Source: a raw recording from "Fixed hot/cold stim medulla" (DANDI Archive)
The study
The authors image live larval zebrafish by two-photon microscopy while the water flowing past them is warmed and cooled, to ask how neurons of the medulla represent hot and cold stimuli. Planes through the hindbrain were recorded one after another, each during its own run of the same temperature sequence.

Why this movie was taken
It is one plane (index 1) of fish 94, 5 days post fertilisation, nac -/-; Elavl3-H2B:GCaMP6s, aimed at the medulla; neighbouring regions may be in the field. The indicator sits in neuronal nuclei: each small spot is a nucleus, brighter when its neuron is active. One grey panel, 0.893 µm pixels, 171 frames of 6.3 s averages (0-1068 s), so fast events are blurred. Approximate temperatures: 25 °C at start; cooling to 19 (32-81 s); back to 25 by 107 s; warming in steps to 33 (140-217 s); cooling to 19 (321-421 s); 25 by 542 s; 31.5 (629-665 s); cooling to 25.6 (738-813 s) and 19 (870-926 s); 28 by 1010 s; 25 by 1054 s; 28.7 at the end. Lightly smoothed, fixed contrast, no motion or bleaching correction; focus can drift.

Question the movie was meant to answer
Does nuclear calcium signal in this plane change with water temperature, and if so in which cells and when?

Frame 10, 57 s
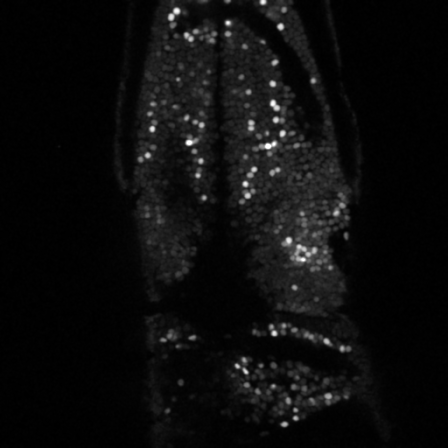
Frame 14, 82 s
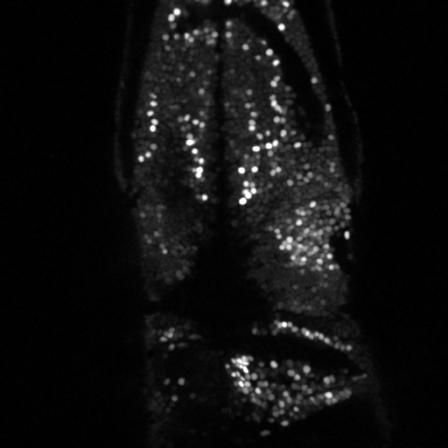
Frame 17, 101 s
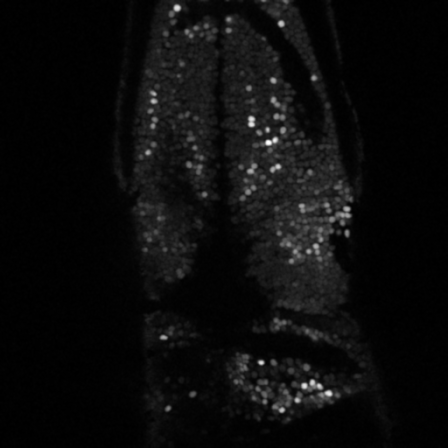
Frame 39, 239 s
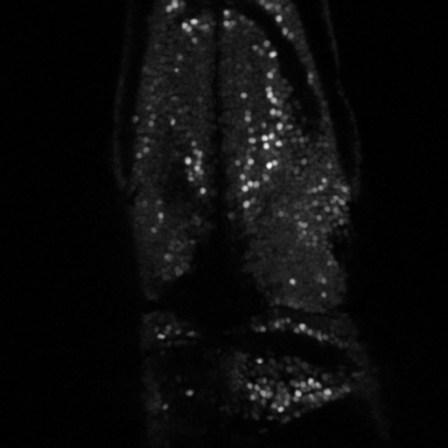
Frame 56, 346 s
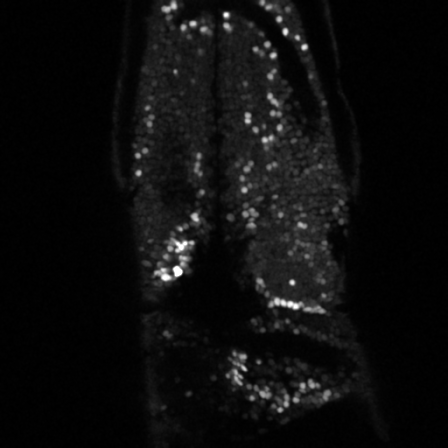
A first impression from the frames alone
Core and row stay silent on cooling from 25 to 19 °C, although a matching column pattern shows nearly the same plane is in focus. The core and row surge on cooling from about 32-33 °C (frames 54-69 and 121-132). They do not surge on cooling from about 25 to 19 °C (frames 8-15 and 141-151). The notes left focus open as an explanation for the first silence. However, the medullary columns show nearly the same nucleus-by-nucleus pattern in both halves at 82-88 s, 484-509 s and 942 s. At 484 s, in that pattern, the core and part of the row are still bright; at 82 and 942 s they are not. A wrong imaging layer is therefore a weaker explanation. The gating is probably biological: a requirement for prior warmth, or a rate or size condition. The response may report loss of warmth rather than arrival of cold. Adaptation cannot explain the first silence, because no earlier ramp preceded it.

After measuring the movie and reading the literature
Some hindbrain cells ignore the first cooling
In one larval zebrafish, nuclei at the front of the hindbrain (probably cerebellum) lit up when water cooled from about 32 °C but most stayed dim when it cooled from 25 to 19 °C, although they were in focus; a second fish repeated the dim first cooling in its row but responded to the later 25-to-18 °C cooling, so recent warmth and the fixed order of the stimuli cannot yet be told apart.

The deciding experiment cannot be done with these files: every movie has the same stimulus order, so recent warmth and order are confounded. A cross-fish test also failed to give one rule.

What is seen is solid in fish 94. A cluster on the ventricular side of one half of the rostral hindbrain and a row along the rostral margin of the other (probably cerebellum, by position only) surge on the two coolings from about 32 °C. All 20 core and 10 row nuclei respond on both. On the first cooling from 25 to 19 °C only 4 of 20 and 2 of 10 rise above 0.05. On the second only 4 of 20 and 2 of 10 rise above the level just before it. That second silence is less clean: the cells were still decaying from the previous surge, and 6 of 10 row nuclei remain above true rest. Among 26 lateral nuclei, 25 respond to each 25-to-19 °C ramp.

Focus is not the cause. The dim nuclear mosaic in the silent ramps matches frames in which the core glows at 0.64-0.80, against 0.14-0.18 for a mirrored control. The focus does drift at other times, but the core nuclei are visible at rest during both silences. Averaging 15 raw frames of a single plane could not erase a response lasting tens of seconds.

In fish 94 a rate or size threshold is unlikely: the third ramp is slower than the first and drove the core after a smaller drop. A contrast signal multiplied by warm history fits best in both fish, but with five parameters, different memory times and poor transfer between fish (R² 0.54-0.65).

Fish 90 is the only comparable replicate. Its row repeats the first silence (2 of 28, equal to the null), its core only partly (17 of 44 respond). The second silence does not repeat: 20 of 28 row and 32 of 44 core nuclei respond to cooling from 24.5 to 18.4 °C, and 0 of 28 and 1 of 44 show both silences. At matched time its core rises no more on the third ramp than on the first. Either warmth is remembered longer in that fish, or cells become responsive after the first heat episode.

The first reader was right about the silence and the focus. A requirement for prior warmth is plausible, not shown; order is nearly as likely. The record reports no result. The nearest paper opened, on mouse spinal projection neurons, found cooling responses set by end temperature rather than starting temperature. Equal drops in random order, including 25-to-19 °C before and after warmth, would decide.

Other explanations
1. Order, sensitisation or state: cells respond only after the first heat episode or as the session proceeds; in fish 94, ramp 4 is then lost to fatigue or hidden in the decay from ramp 3. For: every movie has the same order; fish 90 responds on ramp 4; a 3-parameter sensitised-contrast model fits fish 90 well (R² 0.866 core, 0.936 row) and transfers between fish about as well as the warm-history model (0.55-0.75). Cells were still above rest when ramp 4 began in fish 94. Against: it predicts a ramp 4 response in fish 94 of about 0.3 that was not seen, so it needs a second process; BIC is worse in all four groups. About 40%.
2. Operating range set by current temperature. For: early onset near 29-30 °C in fish 94. Against: fish 90's ramp 4 response; no clear response to 28.2→25.4 °C in fish 94 (0/20, 0/10). In fish 90 9/28 row nuclei did cross 0.05 there, so the evidence is weaker in that fish. About 7%.
3. Rate or size threshold. Contradicted in fish 94; in fish 90 it is only weakly tested, as ramp 3 was small. About 3%.
4. Wrong focal plane on ramps 1 and 4. Contradicted by mosaic match and equal resting brightness. About 3%.
5. Motor or arousal activity on leaving heat. No behaviour in the files; not testable. About 2% as sole cause, and overlaps with 1.

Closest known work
PMC8374708 (opened) is the nearest: mouse lamina I projection neurons with starting temperatures varied. Same: adapting cooling responses; dependence on prior temperature tested directly. Differs: their cooling responses follow end temperature and hardly depend on the starting temperature (a small number of cells did), and warm baselines primed heating responses, not cooling. Left as new: in zebrafish, a compact rostral hindbrain group whose cooling response is nearly absent on the first 25→19 °C ramp and present after warmth.
PMC13121368 (opened in passages): larval zebrafish activity maps; no such cells in the passages read.
PMC10368569 (opened in passages): zebrafish cerebellum review; no temperature response in the passages returned.
PMC4843090 (opened in passages): insect cooling cells; no history gating in the passages returned.
PMC6078193 (tried from memory, not in the open collection). Zebrafish heat-circuit and preoptic-navigation papers could not be read, so an earlier description there is possible.

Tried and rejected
Whole-frame registration was replaced by local registration because of drift. Focus and short-ramp explanations were tested and rejected. Bleaching: the first ramp is the silent one and later ramps are bright, so bleaching cannot explain ramp 1.
Processing: each movie frame averages 15 raw frames (6.3 s) of a single plane, with light smoothing, fixed contrast and no projection. Averaging could hide brief events but could not remove a response lasting tens of seconds that the same processing shows on ramps 2 and 3 and in lateral cells. Ramp 2 saturates the display, so its peaks are lower bounds. Very brief or very dim firing on ramp 1 would be missed.
Model tests: cold level, rate, plain adaptation, current-temperature gate, warm history and sensitisation were fitted; none fits one fish and predicts the other well. A check stopped with an error after the fish 94 core ramps 1-3; only that output is used. Deeper planes were scanned and not counted as replicates.

